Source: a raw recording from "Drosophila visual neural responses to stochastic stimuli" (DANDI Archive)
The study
The authors alter ion channel expression in single cell types of the fly motion-detection circuit and ask how the timing of those cells' signals relates to the speed tuning of the direction-selective T4 (light-edge) and T5 (dark-edge) neurons. The amacrine cell CT1 is one inhibitory input to T4.

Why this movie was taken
It is one of many recordings, across manipulated flies and genetic controls, and was not chosen for what it shows. This living female has RNAi against the calcium channel cacophony in CT1; T4 and T5 carry GCaMP6f (brighter when calcium rises). The optic lobe is imaged at 930 nm. Left: fluorescence. Right: dF/F against each pixel's 25th percentile in the clip, from -30.1% (black) to +442.2% (white), dim pixels damped. The clip covers 0 to 59.69 s (195 frames, each averaging 4 raw frames, at a stated 13 Hz; the series header says 3 Hz, taken to be an error), the first 780 of 12,762 raw frames. Averaging hides fast events. The session included isolated bars, but stimulus type and times here are not stored. Frames appear already motion-corrected, so black margins and jumps can occur; stripes or uniform flicker are probably stray stimulus light. Scale not recorded; orientation may be rotated or mirrored.

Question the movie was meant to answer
When and where, if at all, does T4/T5 calcium change during the visual session in a fly with this CT1 manipulation?

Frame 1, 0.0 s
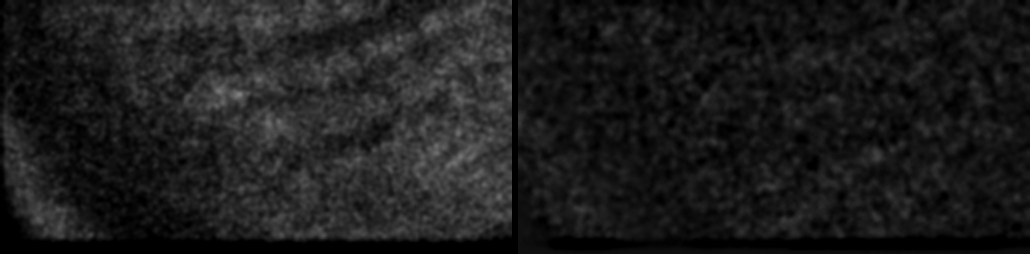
T4 and T5 are near their resting calcium level in this first frame: dF/F is low, grainy speckle throughout, and the faint patches in the close-up are no stronger than photon noise could produce. GCaMP6f still glows dimly at rest, outlining oblique bands of neuropil with darker gaps between them and one slightly brighter patch. These bands are probably layered T4/T5 arbors, perhaps in the lobula plate, but the frame alone cannot establish which neuropil they are. A separate curved rim of signal lies across a dim zone.

From other work, T4 dendrites in the medulla compare light-edge signals from neighbouring columns, and T5 dendrites in the lobula do the same for dark edges. Inputs with different timing make each cell prefer one direction, and their axons sort by direction into four lobula plate layers. CT1, a wide-field GABAergic amacrine cell with nearly independent compartments in each column, provides part of the inhibition. Cacophony is the pore-forming subunit of a presynaptic calcium channel, so its knockdown in CT1 probably weakens or retimes that inhibition. The recording asks when and where T4/T5 calcium rises under this condition; without a control, it cannot isolate CT1's effect.

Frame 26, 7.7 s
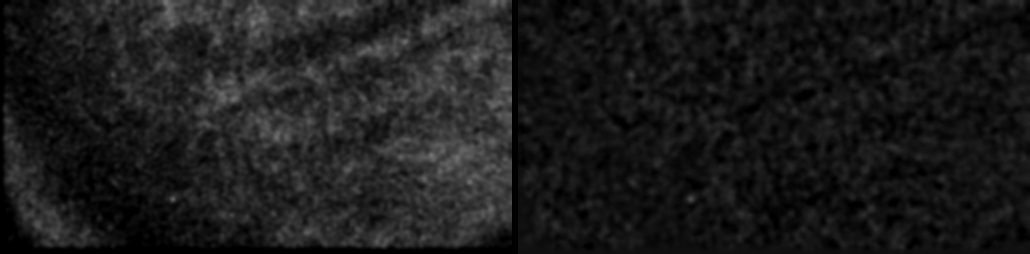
T4 and T5 stay near their resting calcium level throughout these first 8 s. Their dF/F remains a low speckle that rearranges from one sampled moment to the next, and no layer, column or cluster of terminals brightens and holds. The tiny bright point in the dim zone at 7.7 s appears in that frame only, so it is no evidence of a calcium transient. The bands and the brighter patch persist in the resting fluorescence, which suggests that they reflect where GCaMP-filled arbors are dense rather than ongoing activity. Their slightly altered outline at 7.7 s, without a matching dF/F rise, is more likely small brain movement or a focus shift.

The quiet fits T4/T5 cells that are not being driven by moving edges, though stimulus times are unknown. If CT1 inhibition is weakened here, its loss has not produced visible sustained spontaneous activity, but brief or weak signals could be lost in averaging and noise.

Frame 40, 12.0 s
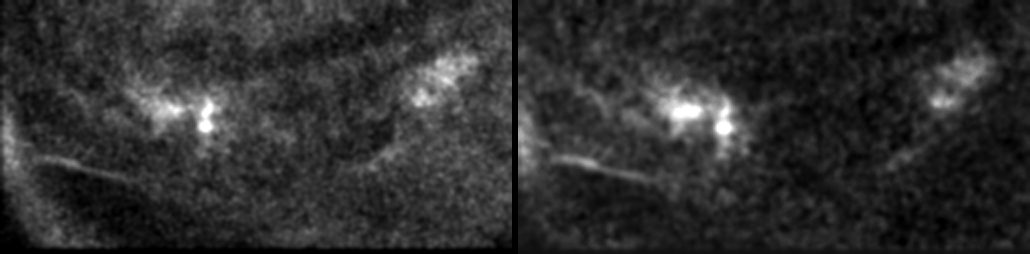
T4 and T5 now leave rest, with calcium rising in small groups of cells while most of the neuropil stays quiet. From about 9 s, faint signals appear in thin processes and part of the rim. By 9.8 s arbor patches far from the rim brighten, then concentrate into a clumped cluster that is still lit at 12 s. That outlasts a single GCaMP6f transient, so those cells probably keep receiving input. A second group closer to the rim appears by 11.4 s. By 12.0 s its site has dimmed and a neighbouring, much stronger cluster has lit, together with a fine process and another stretch of rim.

T4/T5 are retinotopic, so successive patches fit a stimulus crossing or appearing at different points in visual space, though its timing is unknown. The processes may be axons linking dendrites in the rim to terminals in the clusters, but the link is not traced. Despite CT1 knockdown, the responses remain local.

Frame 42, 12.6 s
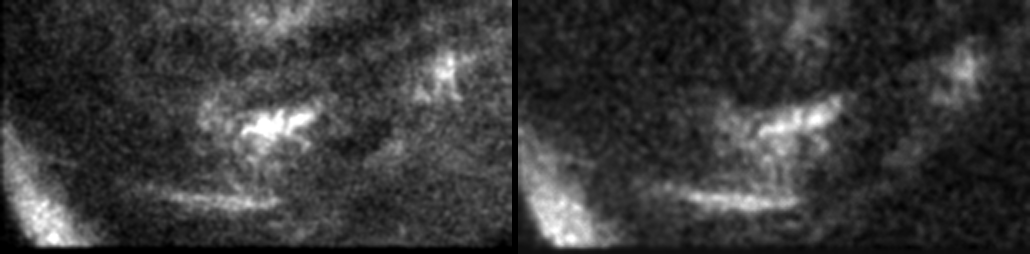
T4/T5 activity is now sweeping through the neuropil, passed from one set of cells to the next. In the central arbors, the clump nearest the rim fades first. Its neighbour stays strong at 12.3 s while branches beyond it light up, and by 12.6 s the peak is an elongated strip farther from the rim. Calcium moves along the rim at the same time: one end peaks near 12.3 s, and the other reaches almost 400% dF/F at 12.6 s. In a thin band of fibres beyond the rim, the segment next to the rim dims as a farther stretch brightens. The far cluster keeps its position, which argues against bulk brain movement.

This is far too slow for signal conduction within one neuron, so successive retinotopic columns are probably being driven by a moving edge or bar. Rim, fibres and clumps advance together, which fits T4: its dendrites lie in medulla layer 10 and respond to light edges, and its axons end in the lobula plate (PMC7240302). The rim is then probably that dendrite layer, the thin band T4 neurites and the clumps their terminals, though no fibre is traced end to end. Sites dim within about 0.3–0.6 s, so the cells can still end their responses despite CT1 knockdown. A weak new patch also appears beyond the central arbors, opposite the thin band.

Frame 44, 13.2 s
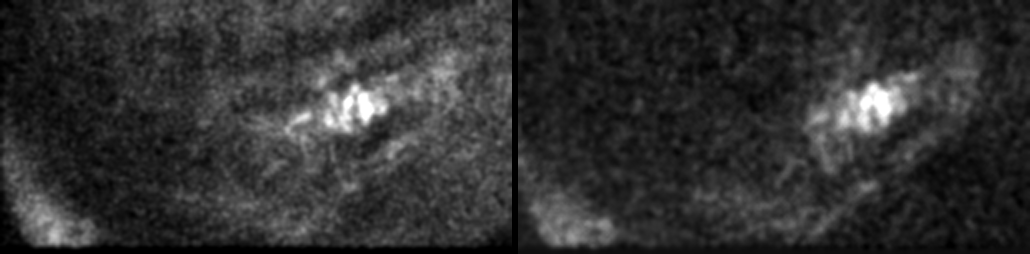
T4/T5 activity keeps sweeping through the central arbors away from the rim, with the leading clumps at or near the top of the dF/F scale. At 12.9 s the strip has become a row of intense clumps. By 13.2 s the rearmost of them has lost about half its signal and the peak sits in the next group, so trailing cells fall while those ahead are recruited. The clumps look like separate terminals or small arbor tufts, which suggests that individual columnar cells are taking turns as an edge or bar moves on.

The thin band falls from its 12.6 s peak of about 330% to 100% at 13.2 s, and the far cluster dims too. The rim's active end lies at the edge of the imaged field; it holds through 12.9 s and halves by 13.2 s. If the rim holds T4 dendrites, the cells that supply the still-active clumps may now lie outside the imaged part of that layer, although a contribution from T5 terminals would look the same here. A faint oblique process and a small spot appear beyond the band's fading end, but are too weak to assign. Despite CT1 knockdown, the response remains confined and keeps ending behind the front, although normal timing cannot be judged without a control.

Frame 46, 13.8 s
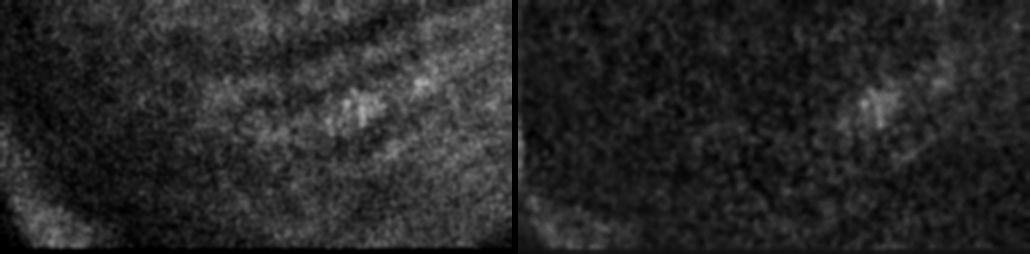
T4/T5 calcium now falls almost everywhere, and the sweep ends instead of passing to new cells. The last central clumps decline over about 0.6 s, from the top of the dF/F scale at 13.2 s to roughly 290% at 13.5 s and 160% at 13.8 s, so a moderate signal remains where the peak had been. Weak signal extends along the band beyond them at 13.5 s, but no strong new front forms. The rim falls to less than a quarter of its peak, the far cluster dims too, and a short segment of the thin band lingers faintly. The oblique process and spot beyond that band disappear by 13.5 s.

The shared fall suggests that the stimulus stopped or left the imaged cells' part of visual space. The slower tail probably reflects calcium clearance and GCaMP6f unbinding. The resting bands remain visible, so complete loss of focus is unlikely, although a small focus shift may contribute. Even with CT1 knockdown, there is no strong sustained after-response in these columns.

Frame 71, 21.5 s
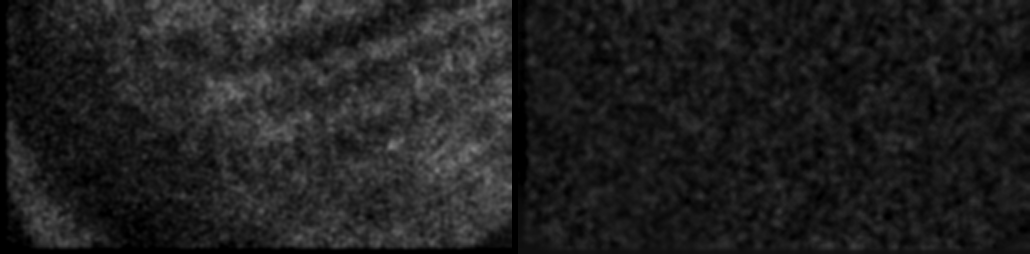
A separate set of T4/T5 processes has a calcium rise as the central sweep dies away, and then the whole imaged region returns to rest. A long oblique strip beyond the thin band lights in order: its end on the rim side appears at 14.2 s and peaks near 200% at 14.5 s, while the opposite end is still rising and peaks near 140% at 15.4 s, when the first end has fallen to about 80%. Activity therefore passes along the strip away from the rim within about 1 s, as in the central sweep. The strip brightens in fluorescence too while the resting bands stay visible and in place, so a focus shift is the less likely cause. By 16.3 s it has mostly faded, leaving a thin segment that is barely detectable at 17.8 s. From 19.1 s only speckle remains.

The strip follows the fine oblique fibres visible at rest, so it may be neurites running between lobula and lobula plate, or a T5 dendrite layer seen edge-on; neither is traced. Its late turn could mean another edge of the same stimulus or a new one. This corrects my suggestion that the stimulus had stopped or left all the imaged cells' visual space by 13.8 s. Despite CT1 knockdown, T4/T5 again settle to baseline.

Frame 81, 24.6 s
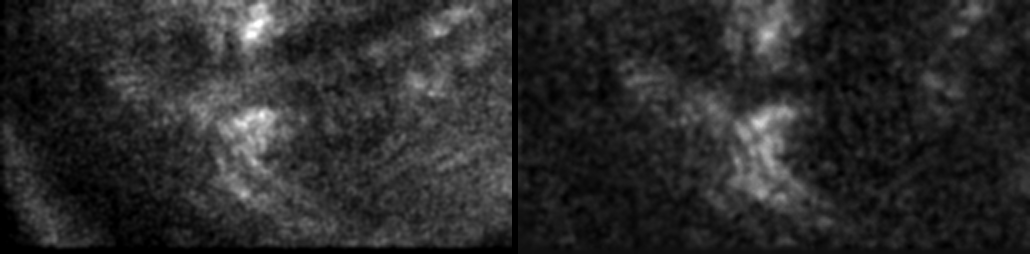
T4/T5 respond again, first in the far cluster and then as a sweep into the central arbors. From 22.2 s a row of terminal-like clumps brightens in the far cluster, with a more diffuse patch in the next band and faint signal toward the far corner by 22.5 s. The row and patch weaken but persist to 24.6 s, so their cells probably keep receiving input. At 23.7 s a separate patch lights at the neuropil's edge beside the dim zone. Signal strengthens farther in by 24.0 s, and by 24.6 s the peaks occupy two central sites on either side of a dark gap, with only weak signal behind. Two sites active together fit layers sharing a retinotopic position.

Fine strands shift inward with the clumps, which supports reading them as axons of the active columnar cells, though no continuous link is traced. These strands curve away from the rim, toward the far corner. The far-cluster-then-sweep order resembles the first episode and hints at a repeated moving stimulus, but the rim stays near rest (below 20% dF/F, against nearly 400% before). If the rim is the T4 dendrite layer, this sweep is probably carried mainly by T5, the dark-edge cells, whose dendrites lie in the lobula (PMC7240302). Despite CT1 knockdown, activity still fades behind the front.

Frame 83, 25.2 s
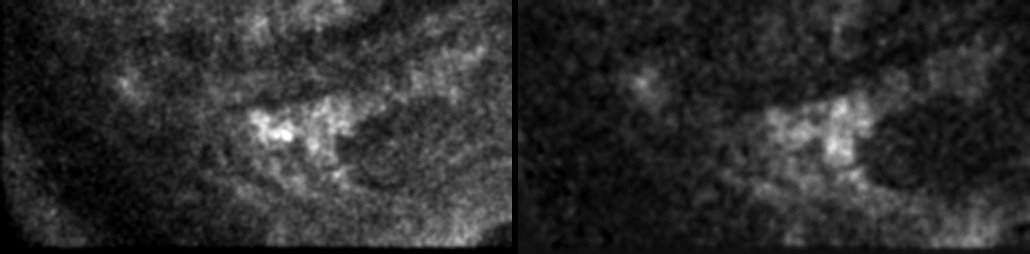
T4/T5 activity in the central arbors peaks at 24.9 s and then passes to the next cells, still moving away from the rim. One clump gains calcium steeply within about 0.3 s while its partner across the dark gap fades, so the two sites do not keep the same time course. Two or more fine, roughly parallel strands light up with the clump, leave its underside and curve toward the far corner. They look like neurites serving the active terminals, which makes the axon reading more plausible.

By 25.2 s the peak lies in neighbouring clumps ahead, with weaker, broader signal along the band. The diffuse patch at the far corner begins to rise, to about 80%, while the rim stays at rest. Clumps, curving strands and corner patch now form one open loop, as expected of T5 cells whose axons turn back from lobula dendrites toward lobula plate terminals. The inactive tissue shifts by far less than a clump's width, so sideways movement cannot explain the advance, although a small focus shift could still affect the strands.

A small site near the dim zone stays lit behind the front, perhaps in cells with separate or prolonged input. It qualifies my statement that activity fades there, but cannot be attributed to CT1 knockdown.

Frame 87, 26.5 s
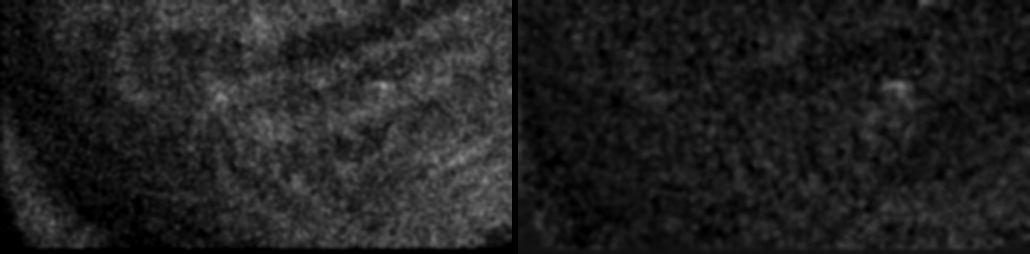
T4/T5 activity makes one last advance and then collapses, so the second sweep ends much as the first did. By 25.5 s the central clumps have lost most of their dF/F and the strongest signal lies farther along the band, with a thin curved strip running toward the diffuse patch at the far corner. That patch peaks with them, at about 100%, and both fade through 25.8 and 26.2 s. One small terminal-like site on the band keeps the same position from 25.5 s and is almost the only signal left at 26.5 s, so its cells were probably driven last or longest.

The advance fits a moving edge or bar leaving the imaged columns' part of visual space. The curved strip follows the earlier strands one step farther from the rim, in company with the clumps, and the inactive tissue barely moves. It is therefore more likely to be active neurites between the corner and the band than an effect of tissue shift. The site near the dim zone fades by 25.5 s, so its signal outlasted the front only briefly. Despite CT1 knockdown, most T4/T5 return near baseline within about 1 s.

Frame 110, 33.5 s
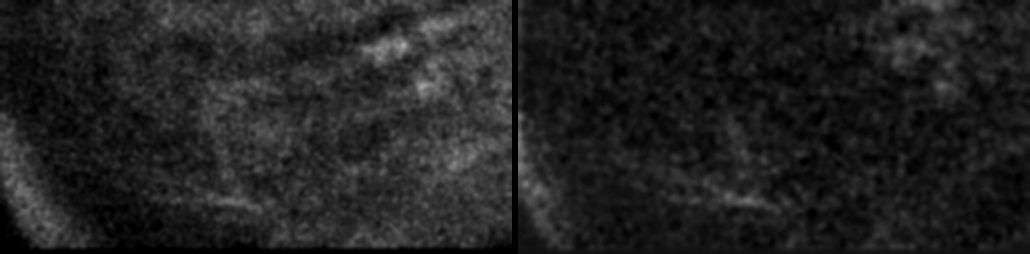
T4/T5 first return to rest, then begin a third response. The last terminal-like site of the second sweep is silent by 27.7 s. At 28.6–28.9 s two fine, nearly parallel processes beside the dim zone brighten, with a weak rise at one central site at 28.6 s only. Both fade by 30.2 s, and speckle remains through 32.3 s. The event is too small and brief to call a response; neurites, or a focus change, could produce it.

From 32.6 s a short oblique process lights at the edge of the imaged tissue, close to where the long strip began in the first episode, and reaches about 90% by 32.9 s. It has mostly faded by 33.5 s, when clumps in the far region brighten together with the rim, now near 70%, and one of the fine processes or a close neighbour. Far-region activity also opened the earlier episodes, roughly 11–12 s apart, so a recurring stimulus is probably driving these columns again. The rim is active this time, unlike in the second sweep, which suggests that T4 cells are included. Despite CT1 knockdown, T4/T5 remain largely quiet between episodes, though this fly alone cannot show whether that is normal.

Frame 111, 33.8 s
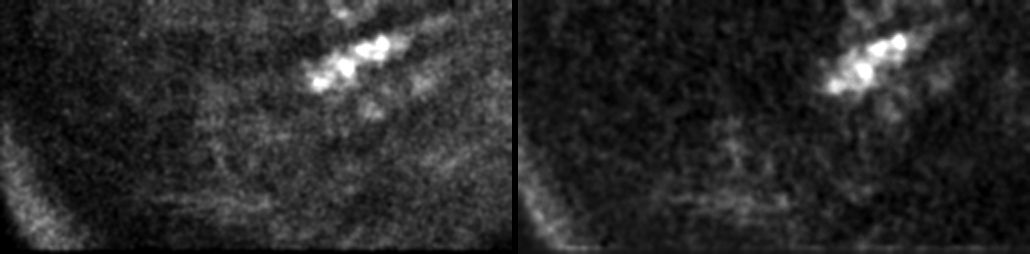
T4/T5 in the far region are now strongly driven: at least four terminal-like clumps in one oblique row go from faint or silent to intense within about 0.3 s, some reaching the top of the dF/F scale. A weaker patch accompanies them in the next band. The clumps probably belong to neighbouring columnar cells in one direction-tuned layer. Their order of recruitment within the row is unresolved, so a bar lying along the row or a fast sweep would look alike. A row with a patch in the next band also opened the second episode, about 11 s earlier, which strengthens the case for a recurring stimulus.

The row extends nearer the rim than the faint sites of 33.5 s. The inactive tissue has moved by far less than this, so the difference is mostly new recruitment rather than brain movement. The rim keeps brightening, from about 70% to 130%, and the sharp process beside the dim zone gives way to several faint strands. Rim and row rise together, as they would if the rim holds dendrites of the T4 cells whose terminals form the row. Despite CT1 knockdown, the strong response remains local.

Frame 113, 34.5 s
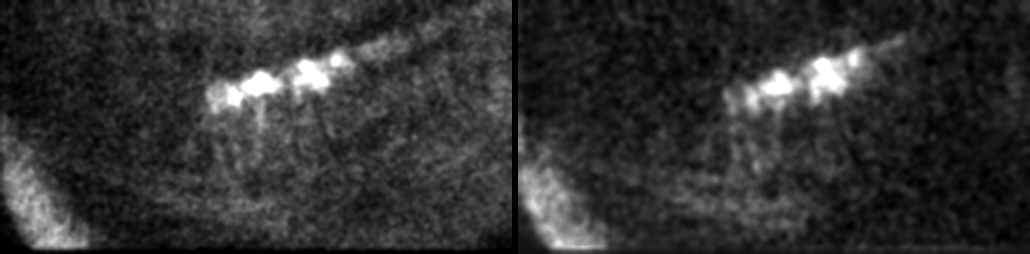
T4/T5 calcium now sweeps along the far row toward the rim. At 34.2 s the end nearest the rim swells into a mass at the top of the dF/F scale while the opposite end weakens; by 34.5 s that mass has broken into separate clumps and a new group has lit beyond it, leaving a faint tail behind. This corrects my view that a bar lying along the row would explain it equally well: recruitment is sequential, as expected when a moving edge or bar drives successive columns. The row also lies one band closer to the dark gap than the two earlier sweeps, which ran away from the rim. T4/T5 subtypes preferring different directions end in separate lobula plate layers (PMC7240302), so this is probably a layer tuned to the opposite direction.

Fine strands now extend sideways from the new clumps, one apparently touching its clump, which strengthens the case that they are axons feeding terminals. The rim climbs to about 240% by 34.5 s, and parallel processes beside the dim zone rise and then blur. Rim, fibres and row rise together, and the inactive tissue barely shifts, so active T4 cells explain this better than brain movement. The patch in the next band fades, so despite CT1 knockdown the strongest response stays within one layer-like row.

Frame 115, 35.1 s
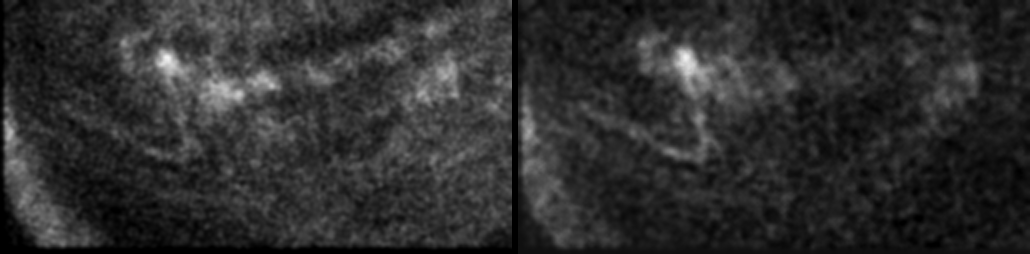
T4/T5 activity advances one more step along the row toward the rim. The rearmost clumps fall to a diffuse glow by 34.8 s while the two nearest the rim hold. By 35.1 s those dim without moving, and a new clump that was silent at 34.8 s exceeds 350% dF/F ahead of them, with weak signal beginning beyond it. This extends the sequential recruitment expected of a moving edge or bar.

A fine process descends from the new clump and bends sharply into a longer branch slanting back toward the rim. It appears by 34.8 s, before the clump is active, and stays put as the clump brightens. Its course is what a T4 cell should show, a neurite leaving medulla dendrites and turning to end in a lobula plate layer, and it is the best support so far for neurites joining terminals, but two crossing processes could look alike.

The part of the rim that was brightest fades, while its other end stays near 200%. In the first sweep calcium crossed the rim in the reverse order, so rim and clumps both reverse, as retinotopically linked dendrites and terminals should. A faint patch appears in the next band's far part. Despite CT1 knockdown, the clumps lose most of their signal within 0.3–0.6 s.

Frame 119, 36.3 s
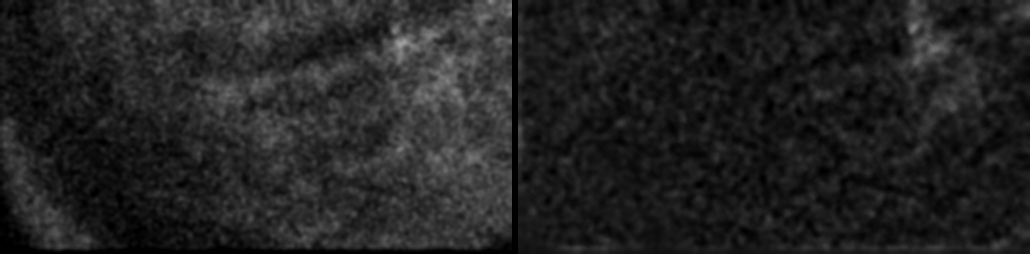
T4/T5 activity takes one more step toward the rim, then ends there while another group stays active in the far part of the next band. By 35.4 s the weak site ahead has become an intense clump and its predecessor has dimmed in place. Both clumps fade sharply by 35.7 s and are gone by 36.0 s, as expected when a moving edge or bar leaves those columns. The bent process dims along with the older clump, leaving only a faint stretch beneath it at 35.4 s. That supports a shared cell, although a focus shift could also hide it.

The far patch persists for over a second and brightens in fluorescence, so it is calcium rather than tissue movement. From 35.7 s a site beside the dark gap lights up, and it outlasts the fading original patch. This may be another retinotopic handover. Despite CT1 knockdown, the row recovers within about 0.6 s.

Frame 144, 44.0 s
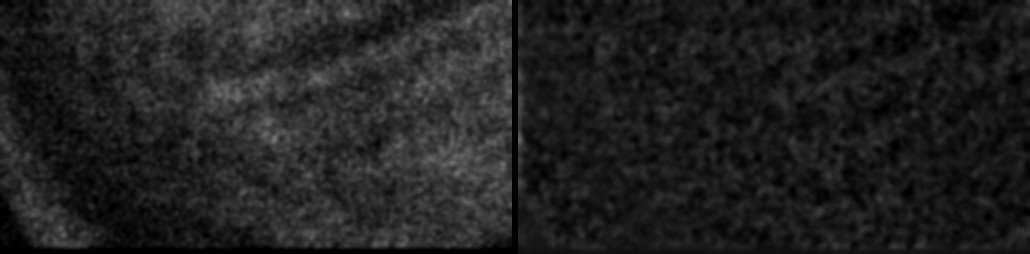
T4/T5 cells in the far part of the band beside the dark gap give the strongest response since the row fell silent, then return to rest. At 37.2–37.5 s the weak activity there becomes a compact group of intense clumps, with a lit spot or process across the gap. The clumps cover the area of the fading patch as well as the newer site, so my suggested handover between them was too simple.

The brightest clumps hold their positions and stay above half their peak for more than 2 s, then decline by 39.7 s. In the row, most clumps lost their signal within 0.3–0.6 s. Two of the stationary clumps lie exactly where the far cluster was active for about 2 s before the first sweep, so the same columns have now given prolonged responses twice. That suggests continued drive, perhaps from a stimulus moving along another axis. It need not reflect weakened CT1 inhibition: a control fly carrying the RNAi transgene without a target cell holds one stationary site above 300% for at least 4 s and another above half maximum for about 2 s.

Only a trace remains at 40.0 s, and T4/T5 are quiet through 44.0 s. If the roughly 11–12 s recurrence is real, another episode should begin soon.

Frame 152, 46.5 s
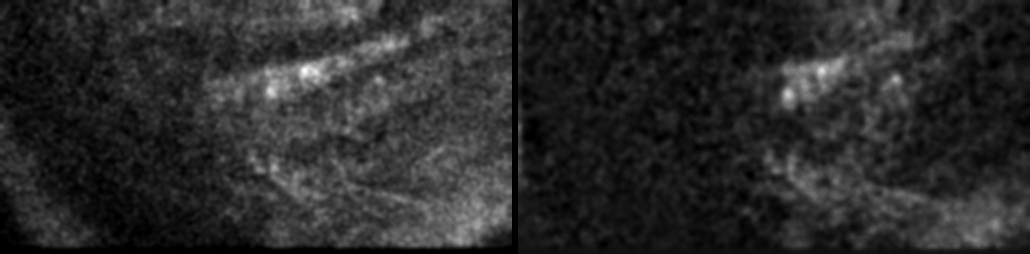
T4/T5 stay quiet through 45.5 s, then enter a fourth episode roughly 12 s after the third began, which supports a recurring stimulus. A short stretch beside the dark gap lights at 45.8 s. By 46.2 s clumps on both sides of the gap are active together with a hooked process that runs toward a diffuse patch at the neuropil corner. By 46.5 s most of those clumps have faded to a small spot, and strong signal occupies the stretch of band nearer the dim zone. The active part therefore moves toward the rim, opposite to the earlier central sweeps, so the stimulus may now move the other way.

The fine processes shift by a similar amount in the same direction. The rim keeps its position, so bulk brain movement cannot explain such a large shift. This is good support for axons of successive columnar cells lighting with their terminals. The corner patch reaches about 140% while the rim stays at rest, as in the second sweep. T5 dendrites lie in lobula layer 1 and T4 dendrites in medulla layer 10 (PMC7240302), so the patch is probably lobula and these cells mainly T5, though that is inferred from position. Despite CT1 knockdown, trailing clumps again lose most of their signal within about 0.3 s.

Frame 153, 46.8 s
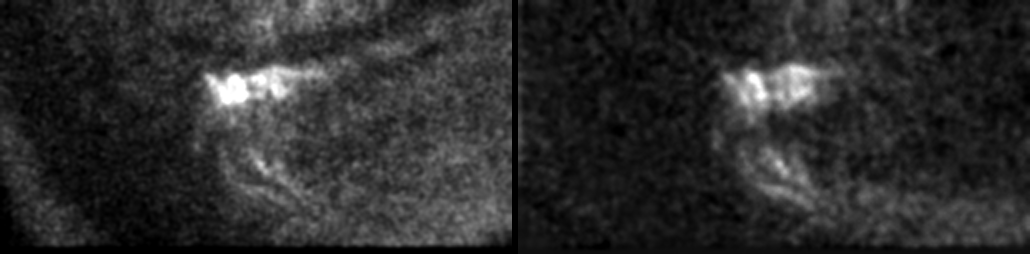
T4/T5 activity takes another step toward the rim and intensifies sharply within about 0.3 s. The strongest clumps now form at the neuropil edge beside the dim zone, including a paired or elongated one where dF/F was near rest at 46.5 s. The small active site just behind them broadens into a second group, while the trailing stretch of band falls back almost to baseline. This sequential recruitment fits an edge or bar crossing neighbouring retinotopic columns.

The fine processes again light closer to the rim, now as several curved, roughly parallel strands, while the long process and the corner patch lose most of their signal. That strengthens the axon reading, although no strand can be followed into a clump. The dark gap above the band has also changed outline, so tissue or focus movement may contribute. It is unlikely to explain the whole response, since new clumps become very bright and the distant rim holds its position. Despite CT1 knockdown, the response stays confined to a short stretch of the band.

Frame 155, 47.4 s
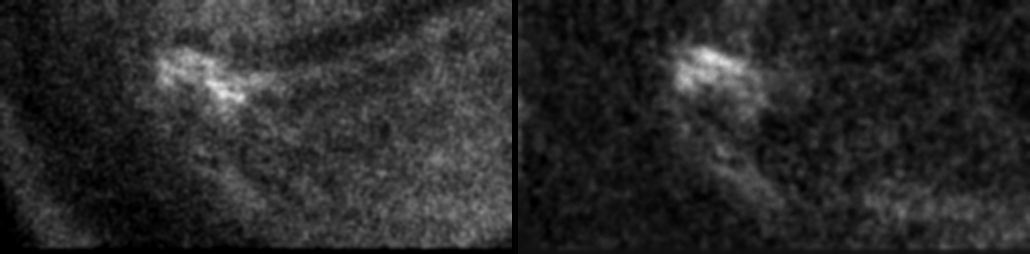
T4/T5 activity takes a further step toward the rim, peaking and then weakening. At 47.1 s the clumps at the neuropil edge reach the top of the dF/F scale while the group behind shrinks, and weaker sites appear ahead, bordering the dim zone. By 47.4 s those leading sites carry the strongest dF/F, and the former peak keeps only a moderate residue. Recruitment is still sequential, as expected of an edge or bar crossing neighbouring columns.

At 47.1 s a fine curved process can be followed almost to the underside of the brightest clump, with a small spot beside it. This is better evidence than at 46.8 s that an axon joins a terminal, although overlapping processes remain possible. It gives way to a diffuse streak as the clump fades, but the remaining signal also blurs, so a focus shift probably contributes to both losses. That makes this decay a poor measure of how CT1 knockdown affects response duration.

